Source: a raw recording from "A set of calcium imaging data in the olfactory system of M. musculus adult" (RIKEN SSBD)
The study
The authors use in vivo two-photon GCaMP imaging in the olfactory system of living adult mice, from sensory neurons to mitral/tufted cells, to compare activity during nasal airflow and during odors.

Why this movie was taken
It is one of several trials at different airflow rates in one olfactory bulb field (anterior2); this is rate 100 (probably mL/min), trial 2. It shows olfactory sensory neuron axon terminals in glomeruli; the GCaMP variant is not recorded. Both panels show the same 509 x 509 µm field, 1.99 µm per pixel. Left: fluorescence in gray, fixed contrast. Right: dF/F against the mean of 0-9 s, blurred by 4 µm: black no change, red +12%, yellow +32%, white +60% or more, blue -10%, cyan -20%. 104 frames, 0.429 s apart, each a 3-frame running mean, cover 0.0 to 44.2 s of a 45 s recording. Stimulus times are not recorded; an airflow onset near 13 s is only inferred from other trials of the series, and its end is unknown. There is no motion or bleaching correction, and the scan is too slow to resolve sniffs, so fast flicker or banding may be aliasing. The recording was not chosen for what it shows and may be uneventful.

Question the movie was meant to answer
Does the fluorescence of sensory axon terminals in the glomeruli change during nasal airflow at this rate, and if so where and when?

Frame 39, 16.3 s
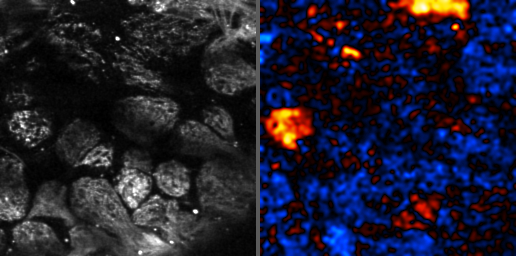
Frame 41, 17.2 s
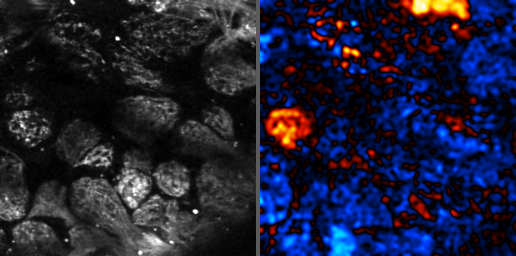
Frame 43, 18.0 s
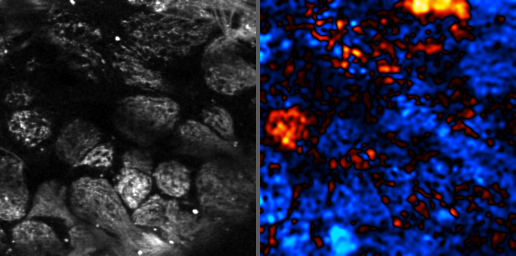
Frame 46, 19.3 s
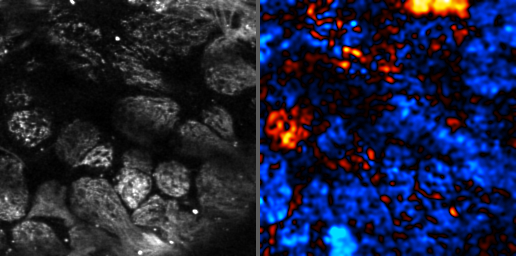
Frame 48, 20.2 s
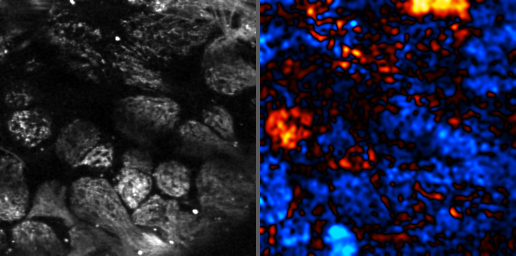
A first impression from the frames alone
One terminal territory loses resting signal while other channels are driven. Seen: the patch falls from near baseline to about -17%, holds for more than 5 s, and recovers by about 29 s, while fluorescence just outside changes much less. It also ignores the partial recoveries shared by the rest of the packed cluster. The notes record the same decrease in other trials of this field. Known: sensory axons have resting activity that can fall, and terminals carry inhibitory receptors. Inference: airflow may lower tonic firing of one receptor population, clean air may remove an ambient odor that drives it at rest, or lateral inhibition may cut resting calcium entry.

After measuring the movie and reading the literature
Airflow trials dim one glomerulus below rest
In six of six trials in one mouse field, during the presumed flow of air through the nose, the nerve endings in one compact patch of the smell centre became dimmer than at rest, most in the single trial at the strongest flow, while close neighbours changed much less; why they dim is not known.

What could not be tested comes first: there is no static label, no no-flow trial, no breathing or stimulus trace and no drug. The dimming is seen; its cause is not.

In six of six trials of one field, one glomerulus-sized patch of sensory terminals at the lower image edge dims during the presumed airflow. In the main movie it starts to fall at about 16 s, is about 24% down at 18-25 s, half-recovered at 26 s and back to baseline at 28-31 s. The fibre-wrapped and left-hand glomeruli dip by 9-12% and partly recover while the patch stays down, as the first reader said. The reader's -17% is an underestimate.

The loss is 19% at rate 50, 23-24% in three trials at 100, 26% at 200 and 48% at 300. Except at 100 each rate is one trial and trial order is unknown, so grading by flow is suggestive. In every trial the patch exceeds all random placements of its outline over tissue. Quiet windows change by at most about 5%, and shift, blur and between-trial structure fitted on nearby tissue predict between -6.5 and +5%. These argue for a calcium fall. But that fit explains little of the nearby variance, texture also changes in neighbours at 300, and one trial (200_2) moved by half a pixel and did not recover fully. Axial movement is unlikely, not excluded. Frame averaging cannot create a ten-second dip, though display scaling affects its size.

'One territory' is too strong. A top-left area falls in six of six trials with a similar time course, and a far-left glomerulus falls in five of six. The main patch is the deepest and cleanest.

The cause is open. I lean slightly towards reduced firing in the nose, because the dip is already strong when little of the field is driven, grows only twofold from 100 to 300 while field excitation grows about twentyfold, and largely spares close neighbours. Against this, a slow running average of field excitation follows the patch in all six trials (r -0.83 to -0.98), which slow presynaptic inhibition in the bulb would also give. Odor washout, a contaminant, lost breathing drive and direct suppression by flow cannot be separated.

The probable source paper could not be read; the record has no text. The nearest opened paper, PMC6768483, already reports negative responses of sensory glomeruli to clean-air pressure and mild dorsal suppression. What remains is a clear two-photon example of a known kind of effect in a single field.

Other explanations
1. Slow presynaptic inhibition (GABA-B/D2) driven by active glomeruli, about 35%.
For: leaky field excitation tracks the patch in 6 of 6; onset lags the driven glomerulus by 1.7-3 s at rates 50-200; depth greatest at 300.
Against: nearby glomeruli are largely spared; large dip at 50. No drug test.

2. Ambient odor washed out, or an air-line contaminant suppressing one receptor, about 20% (nasal class).
For: glomerulus selectivity. Against: nothing measured. Air composition unknown.

3. Loss of breathing-driven drive during imposed flow, about 15% (nasal class).
For: precedent in PMC6768483. Untestable at a 2.3 Hz scan without a breathing trace.

4. Direct suppression of tonic firing by flow, about 15% (nasal class).
For: rate ordering. Against: thin replication.

5. Axial movement, focus or absorption, about 8%.
For: stimulus-locked drift up to 0.35 px at 300 and 0.5 px in 200_2; shared texture loss at 300; rim spot (240,67) dims too, and the brightest spot is saturated, so there is no static reference.
Against: -48% beside neighbours at +2 to +4% at 300; failed prediction from nearby tissue. Not formally excluded.

6. Other indicator effects (for example pH), about 7%. Not testable here.

7. Bleaching: against, main and 100_1, 100_3, 50_4 return above baseline; 200_2 alone stays low and drifted before the stimulus.

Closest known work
Nearest opened: PMC6768483 (passages read). Same: sensory terminals (OMP-GCaMP6f), clean air, anesthetized mice; lateral-bulb glomeruli respond negatively to positive pressure change, an example ventral glomerulus mostly loses its breathing response during air, and the dorsal bulb shows 'only mild response suppression'. Differs: wide-field, breathing responses, pressure rather than flow. Left as new: only a two-photon example of one sharply bounded glomerulus falling below its own resting level in 6 of 6 trials of one field.

PMC13116878 (passages read): resting glomerular calcium depends on airflow and slightly on ambient odor; mentions 'Inhibited-glomeruli' for odorants (its ref. 18, not read). Differs: awake, minutes-long, no fall during imposed flow in the passages read.

PMC7335155 (passages read): odor antagonism in sensory terminals and somata; differs, mixture effects, not air below rest.

PMC11021479 (passages read): suppression described for cortical feedback boutons. PMC7378796 (passages read): terminals lock to breathing.

Not opened, abstracts only: PMC5676773, odor inhibition of Drosophila sensory neurons; PMC10733964, presynaptic GABA-B in the accessory bulb.

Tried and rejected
- Duplicated frames and saturation as causes: rejected.
- Projection or averaging as cause: the 3-frame running mean (about 1.3 s) and light smoothing can blur onset and edges but cannot make a 10 s dip; the black point and gamma can scale its size; these are single planes, not projections, and the dip is in the gray panel as well as dF/F. The first 45 s excerpt is complete enough to show baseline and recovery.
- Chance or generic dip: rejected in 6 of 6.
- Bright spots as static reference: uninformative.
- 'Only one territory': rejected.
- My earlier argument that the patch ignores adaptation of driven glomeruli: withdrawn after a check.
- My earlier 'full recovery' in all trials: withdrawn (200_2).
- Flow-dependent latency: not claimed; amplitude-dependent threshold.
- Top-left area: its mask is much brighter at 300 (48 against 28-31 gray levels), so its values there are less secure.
- PMC3690468 not open; searches used up.

